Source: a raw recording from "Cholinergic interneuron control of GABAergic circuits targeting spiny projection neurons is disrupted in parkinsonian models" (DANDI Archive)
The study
The authors ask how striatal cholinergic interneurons, which release acetylcholine, act on the GABAergic circuits that regulate spiny projection neurons, and compare healthy mice with mouse models of Parkinson's disease. They use brain slices, optogenetic stimulation, simulations and imaging.

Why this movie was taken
It is one of many repeated trials collected to measure electrically evoked acetylcholine release in control and Parkinson's-model mice. This is a control male C57BL/6 mouse (mouse 3 of its group, slice 2, field 4, trial 2). A 280 µm sagittal slice of striatum is imaged by two-photon microscopy (920 nm). GRAB-ACh3.0 is a membrane sensor that brightens when it binds extracellular acetylcholine. Left: fluorescence, fixed contrast. Right: dF/F against the 3 s before the pulse, from -20% (black) to +150% (white). The field is a disc 50 µm across; black corners and central dot are unscanned. The clip runs from 0 to 9.761 s (191 frames, about 0.05 s apart). A single electrical pulse from a bipolar electrode outside the field is logged at 4.95 s. Smoothing over 3 frames and in space blurs fast or fine changes; flicker is photon noise; motion and bleaching are uncorrected. The trial was not chosen for what it shows.

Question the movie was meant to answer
Does the acetylcholine signal in this field change around a single electrical pulse, and if so when, where and for how long?

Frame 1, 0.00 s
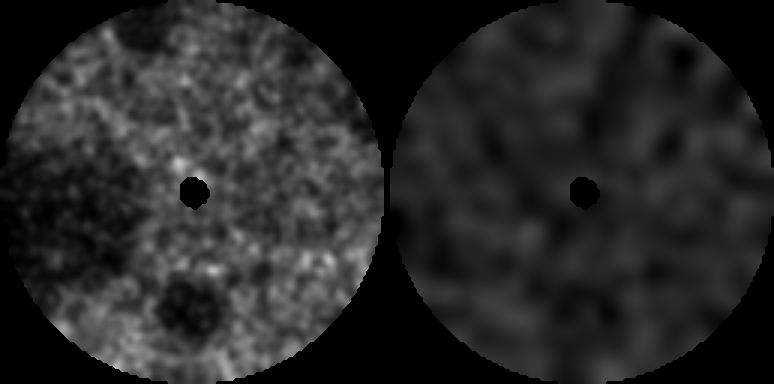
The striatal neuropil is at rest here, almost five seconds before the pulse. GRAB-ACh3.0 sits in cell membranes, so the bright mesh is probably finely packed dendrites, axons and other processes carrying the sensor. The dark gaps exclude sensor-bearing membrane: the two small rounded ones, roughly 7-8 µm across, are probably cell bodies or vessels in section, while the larger one at the field's edge, nearly 20 µm wide, could be a myelinated axon bundle or a large or clustered soma.

In striatum generally, sparse cholinergic interneurons fire spontaneously and supply dense axonal arbors that release acetylcholine. Acetylcholinesterase breaks it down quickly, while muscarinic autoreceptors restrain further release. The transmitter acts on nicotinic receptors on GABAergic interneurons and dopamine axons, and on muscarinic receptors on spiny projection neurons. The pulse should depolarise local axons, including cholinergic ones, and the sensor will report how far and how long acetylcholine rises above baseline.

For now dF/F stays within a few percent of zero on average, with only faint patches that fit photon noise, so no release event stands out. Because dF/F is referenced to the last 3 s before the pulse, a steady tonic acetylcholine level would be hidden in that baseline; flat does not mean absent.

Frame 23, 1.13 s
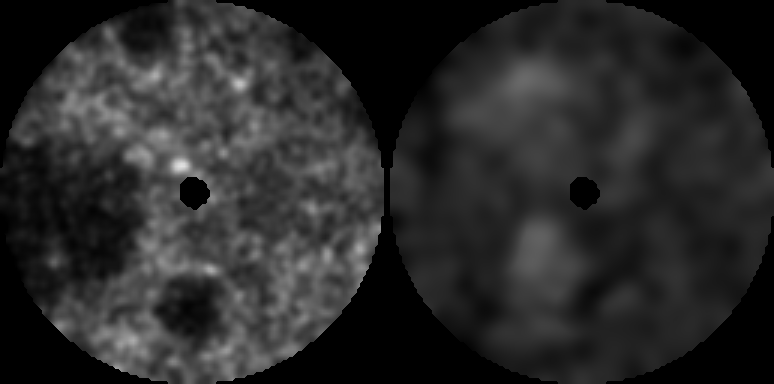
Acetylcholine has probably just been released spontaneously in part of this neuropil, almost four seconds before the pulse. GRAB-ACh3.0 stayed within its flicker through 0.92 s. By 1.13 s, two patches about 10 µm across, one beside the lower rounded dark profile and one in the upper neuropil, rise to roughly 30-40% dF/F, with a weaker lift between them. Both are broader and stronger than the earlier noise, and the dark profiles hold their positions, which argues against a focus shift.

Cholinergic interneurons are known to keep firing without input in slices, so one spike could release transmitter from several varicosities of an arbor crossing the field. The near-simultaneous patches fit this, but separate axons are possible. The rest of the field stays near baseline, so release or its spread seems local; acetylcholinesterase probably helps confine it. Whether the signal now decays as a transient will test this reading.

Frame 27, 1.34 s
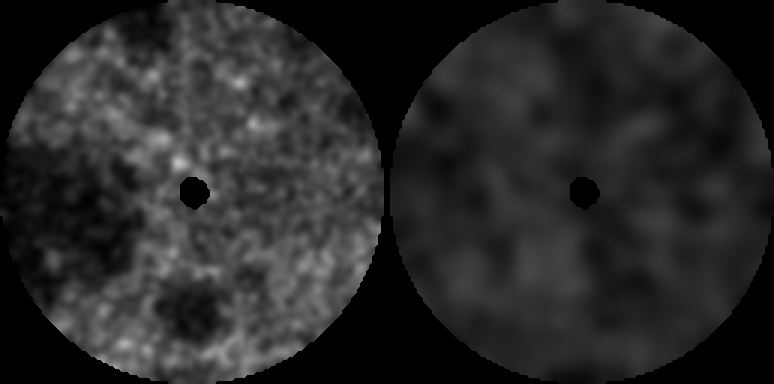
The acetylcholine rise is ending: GRAB-ACh3.0 in both patches falls most of the way back toward baseline within about 0.2 s. The upper patch peaks near 50% dF/F at its core at 1.18 s, then loses half its height in roughly 0.1 s and is down to about 17% by 1.34 s, while the patch above the lower rounded profile fades more unevenly and leaves a residue near 20%. Neither sends a clear front into surrounding neuropil, so any transmitter probably stayed near its release sites, diluted by diffusion and hydrolysed by acetylcholinesterase.

The rise stood eight or more times above the usual local flicker and stayed visible for about five frames, longer than three-frame smoothing can stretch a single noisy frame. That makes photon noise an unlikely cause. A step up followed by a smooth decay supports a brief spontaneous transient over a lasting change in tone, and release from part of a cholinergic arbor remains the simplest reading, although the movie does not show which axons fired. The remaining faint streaks are no stronger than flicker, so I would not count them as new release.

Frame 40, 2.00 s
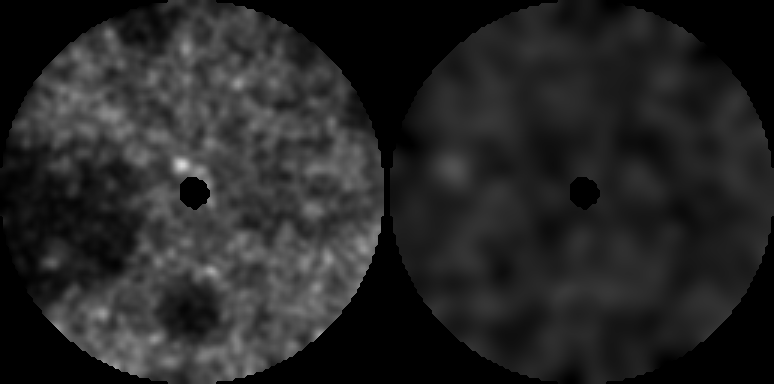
Acetylcholine stays near its resting level over these 0.66 s. The weak residue above the lower rounded profile sinks into the flicker by 1.44 s, and neither earlier patch returns, so whatever happened at 1.13 s left no lasting change in tone.

Cholinergic interneurons in slices typically fire a few times per second, so local axons may well have spiked in this interval. If they did, any release was probably too small, too brief or too far away for GRAB-ACh3.0 to show above the noise, or was part of a steady tone hidden in the baseline. The lack of a repeat means that an event as strong as the one at 1.13 s is not a regular accompaniment of firing here; it says little about the cause of that event.

A small spot at 1.90-2.00 s lies near the upper margin of the large dark profile. Sensor membrane is sparse there, so a few photons give a large dF/F, and I would not call it release. The bright punctum near the field centre persists without a matching dF/F rise, so it probably marks a sensor-rich or autofluorescent structure.

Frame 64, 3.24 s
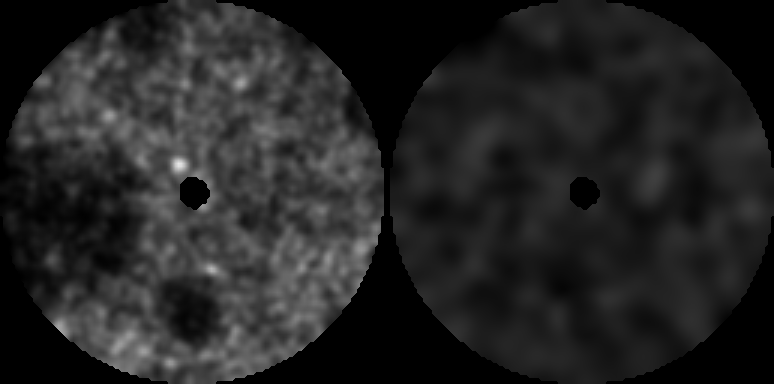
Extracellular acetylcholine shows no convincing change over these 1.24 s, with the pulse still about 1.7 s away. GRAB-ACh3.0 stays near zero dF/F across the neuropil. The spot at the margin of the large dark profile is gone by 2.21 s, and small lifts near the field centre, at 2.62 s and again a little further out at 3.24 s, are no stronger than the flicker and do not recur in one place. A spot at the rim reaches about 25% at 3.13 s but lasts only two overlapping smoothed frames, so it could come from one noisy sample.

Release and breakdown by acetylcholinesterase are probably in balance, with any tonic level folded into the baseline. If cholinergic axons here fired, which is likely over more than a second given their usual slice rates, single spikes evidently gave no broad rise this sensor could resolve. That leaves the rise at 1.13 s as the one clear local event so far. The dark profiles also hold their positions, so the tissue offers a steady reference for the evoked response.

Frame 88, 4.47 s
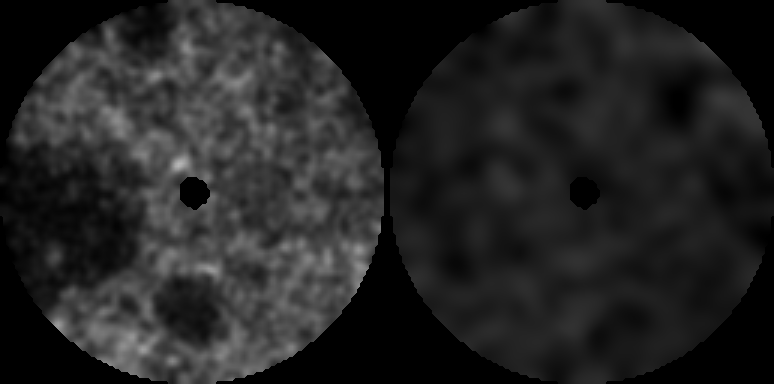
Acetylcholine stays at its resting level up to about half a second before the pulse. Small lifts and dips in GRAB-ACh3.0 appear in different places from frame to frame, including a dark dip in the upper outer neuropil at 4.47 s, and none persists or spreads. That dip is probably photon noise, since a real fall in acetylcholine from a pause in cholinergic firing should affect a wider area.

The dF/F baseline is the 3 s before the pulse, roughly 1.95-4.95 s, so the average here is near zero by construction. Under the flicker the neuropil drifts slowly down, from about 4% above baseline in the first second to about 1% below it now. Bleaching is the likeliest cause, though a slow fall in tonic acetylcholine would look the same. A fast, field-wide rise after the pulse would stand out clearly from so gradual a slope.

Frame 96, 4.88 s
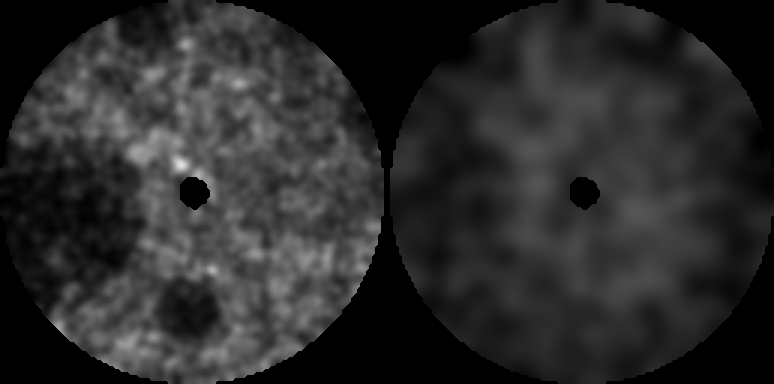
Acetylcholine appears to be starting its evoked rise across the central neuropil. GRAB-ACh3.0 stays within its flicker through 4.83 s, then by 4.88 s reaches roughly 20% dF/F, locally 30%, over most of the field within about 15 µm of the centre. Unlike the two patches at 1.13 s, this lift is broad and almost continuous, as expected if many cholinergic varicosities release together. The dark profiles hold their positions, which argues against movement.

The frame precedes the logged pulse at 4.95 s, but three-frame smoothing gives a quarter of its weight to light collected in the next frame, so this is no evidence of release before the stimulus. Neuropil more than about 18 µm from the centre has not risen at all. The lift is nearly even inside that boundary and absent outside it, as expected if the beam spirals inward and had already passed the rim when the pulse came. I would not infer spread outward from a central source. If this is the evoked response, the signal should climb steeply and fill the neuropil next.

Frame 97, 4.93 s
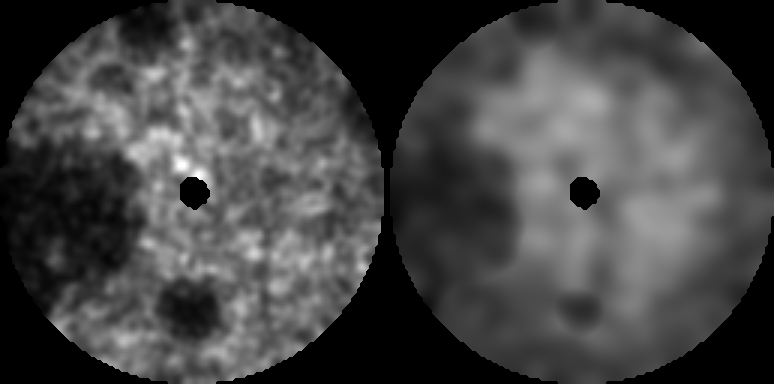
Acetylcholine is now climbing steeply through the neuropil. Within one frame interval, GRAB-ACh3.0 goes from roughly 20% to about 65% dF/F over the central field, locally 80-90%, far beyond its flicker and the patches at 1.13 s. This continued climb makes the pulse the likely cause and a chance spontaneous event unlikely, although smoothing still blurs the exact onset and spreads an abrupt rise over several frames.

The pulse probably fires many cholinergic axons almost together, so that their varicosities release faster than acetylcholinesterase can clear the transmitter. The rise appears in separate parts of the neuropil at once, as expected from distributed release. The rim reaches only about 25%, one step behind the centre, which scan timing explains without a spreading front.

The large dark profile and the lower rounded one rise much less, which fits their scarcity of sensor membrane and shows that the signal comes from the neuropil. Stronger patches within it could reflect denser varicosities, but noise may contribute.

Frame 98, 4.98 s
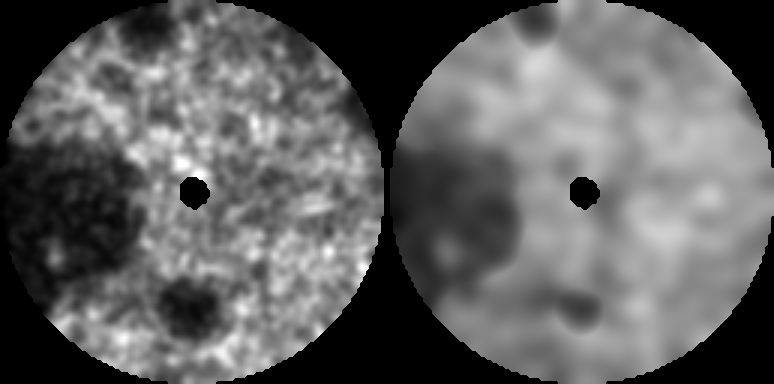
Acetylcholine is now high throughout the sampled neuropil. GRAB-ACh3.0 averages about 85% dF/F in the centre and 75% at the rim, with local patches above 110%; the rim climbs there from roughly 25% in one frame interval. The centre gains less, so its rise is slowing as the rim catches up. That fits near-synchronous release from many varicosities sampled at different moments by the scan, although a small contribution from diffusion or later recruitment of outer axons cannot be excluded.

The slowing need not mean that release continues. A single pulse probably drives only a brief burst, and sensor binding and smoothing stretch the rise beyond it.

The large dark profile reaches only about 20% in the dF/F map, and the rounded ones at the top and bottom also rise less than the neuropil. The map damps dim tissue, so part of this is display: undamped fluorescence in the large profile rises roughly 40%. That is still about half the neuropil's fractional response, as expected if background light without acetylcholine-sensitive fluorescence dilutes it. One small fluorescent spot inside the large profile also rises, perhaps a sensor-bearing process crossing it.

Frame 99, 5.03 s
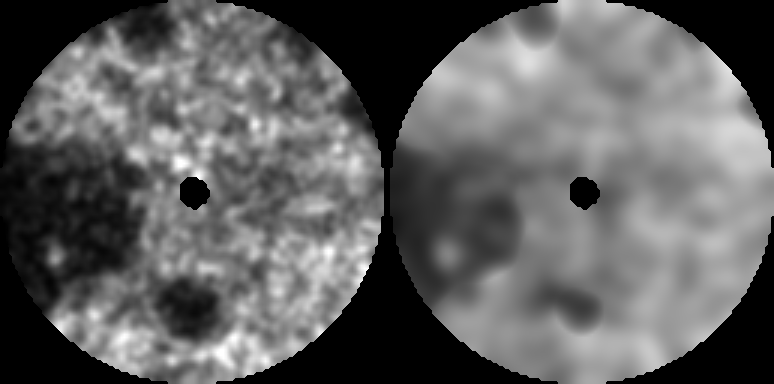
Acetylcholine sensing has probably passed its peak in the central neuropil, where GRAB-ACh3.0 slips from roughly 85% to about 70% dF/F. The rim still gains, from about 75% to 85%, reaching about 120% in places. The fall covers many separate central patches together, so it is more than flicker, though one step cannot establish a decay.

This turn soon after the pulse fits a brief, synchronous release that has largely stopped, leaving diffusion and acetylcholinesterase to lower free transmitter. The sensor unbinds with its own delay, so acetylcholine itself probably began falling earlier.

The centre led the rise and now leads the fall, as a fixed timing offset would predict if the scan samples the rim earlier in each frame. Outward diffusion or later release at the rim remains possible, but no front is visible. The spot inside the large dark profile still brightens, supporting a sensor-bearing process there that shares the rim's lag.

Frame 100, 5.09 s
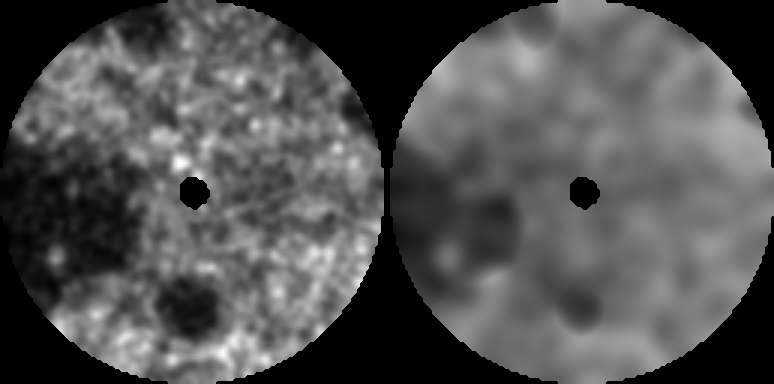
Acetylcholine is now being cleared across the whole sampled neuropil. GRAB-ACh3.0 drops in one frame interval from roughly 70% to 50% dF/F in the centre, and the rim, which had still been gaining, falls from about 85% to 65%. This confirms the decay that one step could not establish. The rim still trails the centre, consistent with a scan-timing offset, and no front moves through the tissue.

A fall everywhere at once suggests that removal works throughout the neuropil, probably by acetylcholinesterase on nearby membranes plus diffusion, after release has largely stopped. The spot inside the large dark profile dims too, so it follows the same transient.

The neuropil as a whole loses about a quarter of its signal in 0.05 s. Sensor and clearance in this tissue are therefore fast enough for the brief local rise at 1.13 s to have faded as quickly as it did if it was real release. The field remains well above baseline, so clearance is unfinished.

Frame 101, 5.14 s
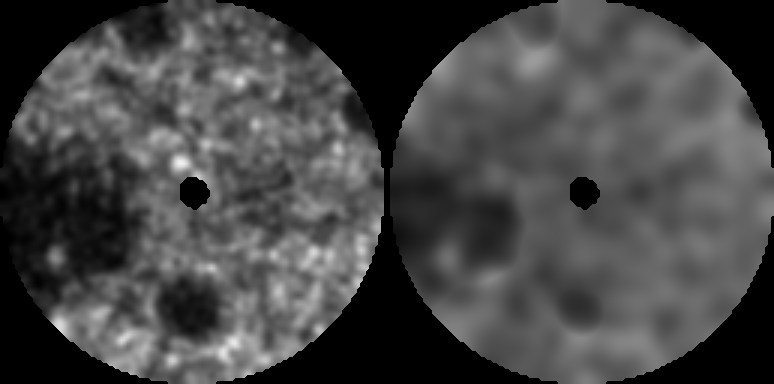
Clearance of acetylcholine continues through the neuropil, and the centre now loses signal more slowly. GRAB-ACh3.0 falls from about 50% to 38% dF/F there, roughly two thirds of the previous step's drop, while the rim falls from about 65% to 47%. The rim therefore still trails the centre along the same course, with no front between them.

A shrinking step is expected when removal scales with the acetylcholine that remains, as for acetylcholinesterase working below saturation together with diffusion. In other striatal slices, a drug that inhibits acetylcholinesterase lengthens the decay of this sensor's single-pulse signal without changing its peak (PMC13449880), so hydrolysis probably sets much of the pace. Sensor unbinding may add a lag, and free transmitter may already be lower than the signal suggests. Continuing weak release is another possibility, but nothing here requires it.

A patch of neuropil just below the upper rounded profile is still near 70%, above its surroundings in both frames. It may mark denser varicosities or slower local clearance, but two overlapping smoothed frames cannot separate that from noise. The response is still well above baseline about 0.2 s after the pulse.

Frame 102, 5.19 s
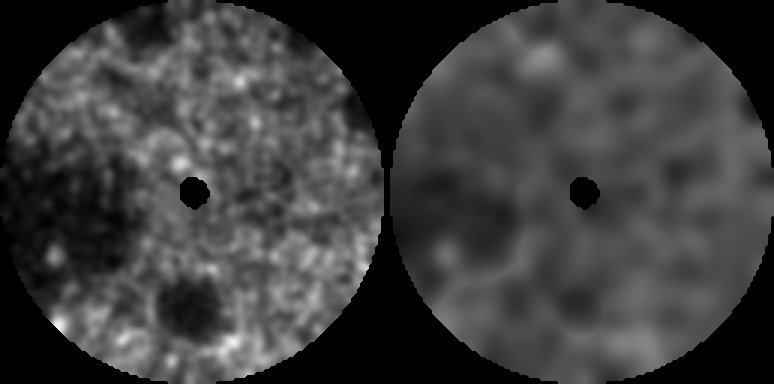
Acetylcholine is still being cleared throughout the neuropil, but each step is now smaller. GRAB-ACh3.0 falls from about 38% to 29% dF/F in the centre and from about 47% to 35% near the rim, leaving roughly two fifths of the peak about 0.25 s after the pulse. The gap between rim and centre narrows as the decay slows. That is what a fixed sampling delay predicts, and it further weakens the case for late release or outward diffusion at the rim.

The slowing still fits acetylcholinesterase and diffusion acting on less transmitter, with sensor unbinding probably setting part of the pace. The patch below the upper rounded profile falls too, from about 70% to 57%, but stays well above its surroundings, so noise is a less complete explanation. It was also among the strongest sites at the peak, so a larger local release decaying on a similar course would explain most of the difference; slightly slower clearance is possible. The mottling elsewhere is within flicker.

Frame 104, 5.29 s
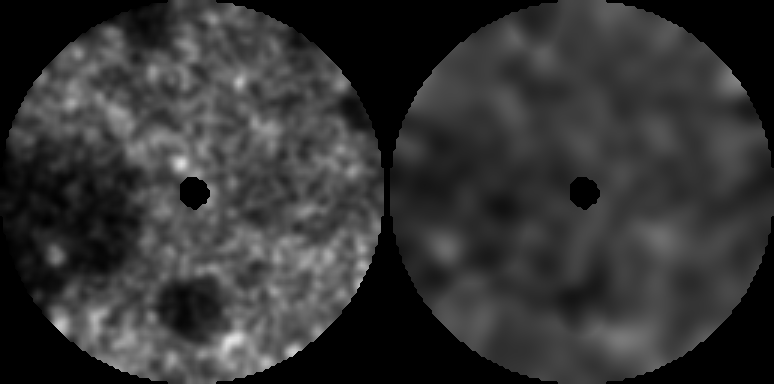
Acetylcholine is approaching its resting level across the neuropil, about a third of a second after the pulse. GRAB-ACh3.0 falls from about 30-35% to roughly 20% dF/F over most of the field. The rim now nearly matches the centre, so the lag has shrunk along with the slope of the decay, as a sampling delay predicts. Acetylcholinesterase and diffusion have probably removed most of the evoked transmitter, and sensor unbinding may account for part of the remaining tail.

The patch below the upper rounded profile drops to about 30%, which weakens the case for prolonged release there and leaves noise or a slightly slower local decay. A small lift outward of the centre, near 40% at 5.29 s, is isolated and close to flicker size, so I would not call it renewed release. The spot inside the large dark profile stays near 40% while the profile around it sits near 10-15%. A sensor-bearing process with slower local clearance is possible, but so few pixels cannot establish it.

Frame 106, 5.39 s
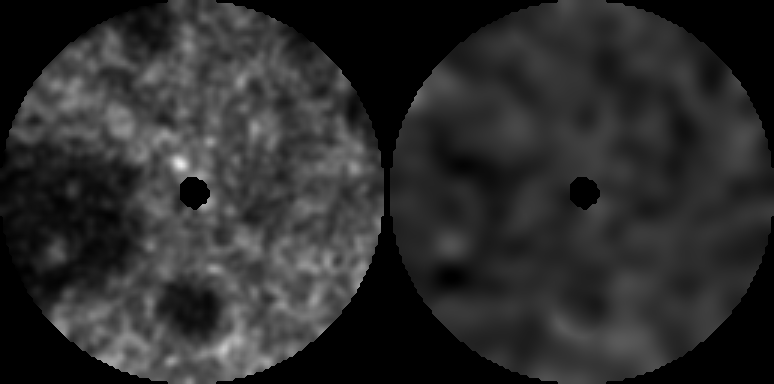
Acetylcholine is almost back to its resting level across the neuropil, about 0.44 s after the pulse. GRAB-ACh3.0 slips from roughly 20% to about 11% dF/F over most of the field, a small but field-wide step that passes through an intermediate level at 5.34 s. Centre and rim are now hard to tell apart.

The response has lost half its peak within roughly 0.15 s and most of the rest in the next 0.25 s, close to a single exponential with a time constant just under 0.2 s. That fits one brief release followed by acetylcholinesterase and diffusion, with sensor unbinding probably shaping the tail.

The patch below the upper rounded profile no longer stands out, so prolonged release there is now unlikely. The lift outward of the centre has also faded, as expected of noise. The spot inside the large dark profile dims to about 25%, and a faint arc persists beside the lower rounded profile; both are near flicker size. Whether the signal settles at baseline or dips below it, as a pause in cholinergic firing might produce, remains open.

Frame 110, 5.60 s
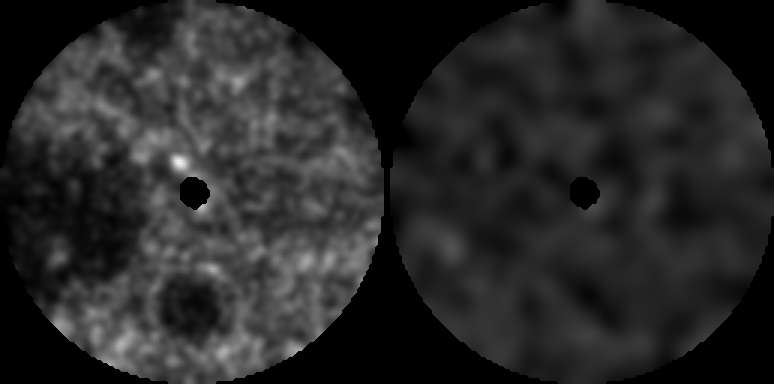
Acetylcholine is close to its resting level across the neuropil, some 0.65 s after the pulse. GRAB-ACh3.0 slips from roughly 11% to about 8% by 5.50 s and 5% by 5.60 s, each step smaller than the last. It is still on the same exponential course rather than level, so a few percent of the evoked tail remains. Acetylcholinesterase and diffusion have probably cleared most of the evoked transmitter, leaving little sign of sustained release.

No field-wide dip has appeared. Small dark patches between the large dark profile and the centre, and later beside the lower rounded profile, are local and shift between frames, so they look like flicker. A pause in cholinergic firing, if one followed the pulse, has not yet lowered any tonic acetylcholine enough to show here, though a small fall could be hidden under the remaining tail or the noise.

The arc beside the lower rounded profile is gone. The spot inside the large profile fades by 5.50 s and lifts again by 5.60 s, which weakens my suggestion of slower local clearance there.

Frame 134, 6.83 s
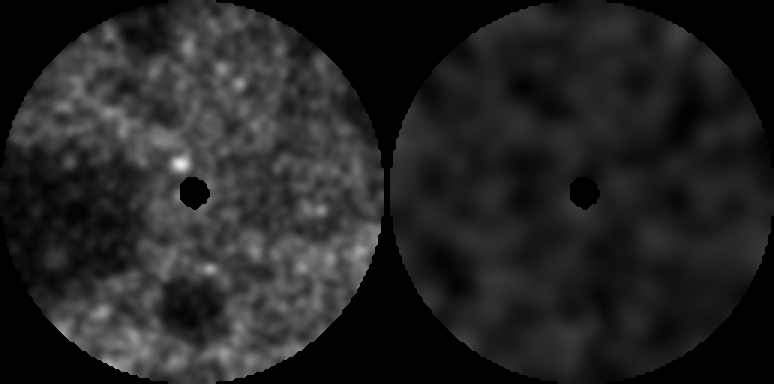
Acetylcholine stays at about its resting level for the next 1.2 s, so the single pulse produced one transient with no visible second release. From 5.81 s onward GRAB-ACh3.0 hovers around zero dF/F throughout the neuropil, perhaps a few percent lower than at 5.60 s, which suggests that the last of the evoked tail has now gone.

Some frames may sit marginally below zero. A pause in cholinergic firing, which can follow strong synchronous activation of these cells, could lower tonic acetylcholine this way, but slight bleaching would do the same, and the shift is too small to separate from flicker. A small lift near the field centre at 6.01 s is absent by 6.22 s, so I would not call it spontaneous release.

The site of the spot inside the large dark profile now dips below baseline at 6.83 s. Its late lift at 5.60 s was therefore probably noise, not lingering transmitter.

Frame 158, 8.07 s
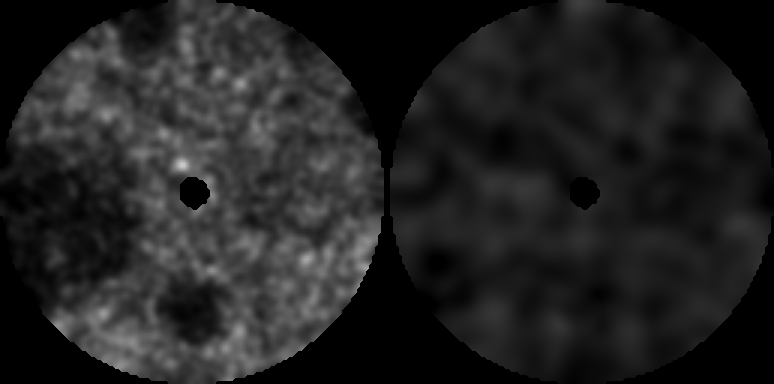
Acetylcholine stays at rest through about 3.1 s after the pulse, with neither a second release nor a repeat of anything like the patches at 1.13 s. GRAB-ACh3.0 remains at or a few percent below zero dF/F across the neuropil. The small lifts, such as the one between the field centre and the large dark profile at 8.07 s, move from frame to frame and are no larger than flicker.

If the marginal shortfall is real, it shows no clear recovery. Pauses in cholinergic firing usually last well under a couple of seconds, so slight bleaching or drift now seems likelier than a pause, although neither is proven.

The site of the small spot inside the large dark profile dips below baseline in several frames, not only at 6.83 s. A few photons, or a thin process shifting slightly out of focus, could explain this without any local fall in acetylcholine.

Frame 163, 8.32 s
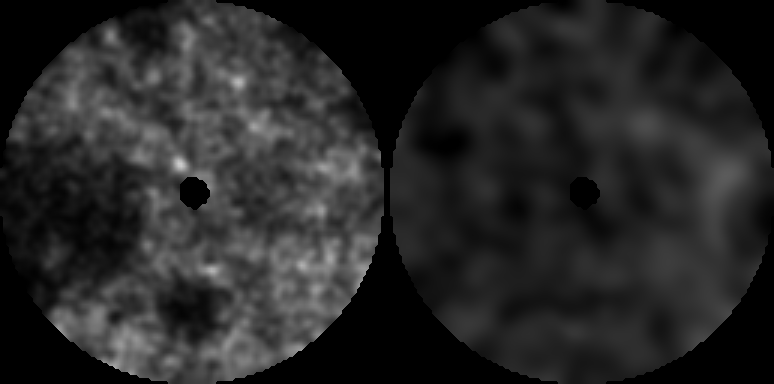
Acetylcholine is probably rising again in part of the neuropil, about 3.4 s after the pulse and so probably unrelated to it. GRAB-ACh3.0 stays within flicker through 8.22 s. By 8.27 s a crescent about 10 µm long lifts near the rim opposite the large dark profile, and by 8.32 s it strengthens to roughly 30-37% dF/F. Weaker lifts, around 15-25%, lie in the neuropil above and below it, while the other half of the field stays near baseline.

This resembles the patches at 1.13 s in size and patchiness, as a spontaneous spike in one cholinergic arbor might produce; the evoked response was far larger and filled the field. In striatal slices, repeated firing of a single cholinergic interneuron releases acetylcholine that this sensor detects each time (PMC10611775), so one cell could suffice. The crescent and its neighbours stand well above the usual regional scatter, which makes photon noise an unlikely cause. A dip deepens at the same time along the upper margin of the large dark profile, but the tissue as a whole has not shifted. Further growth followed by decay would favour release.

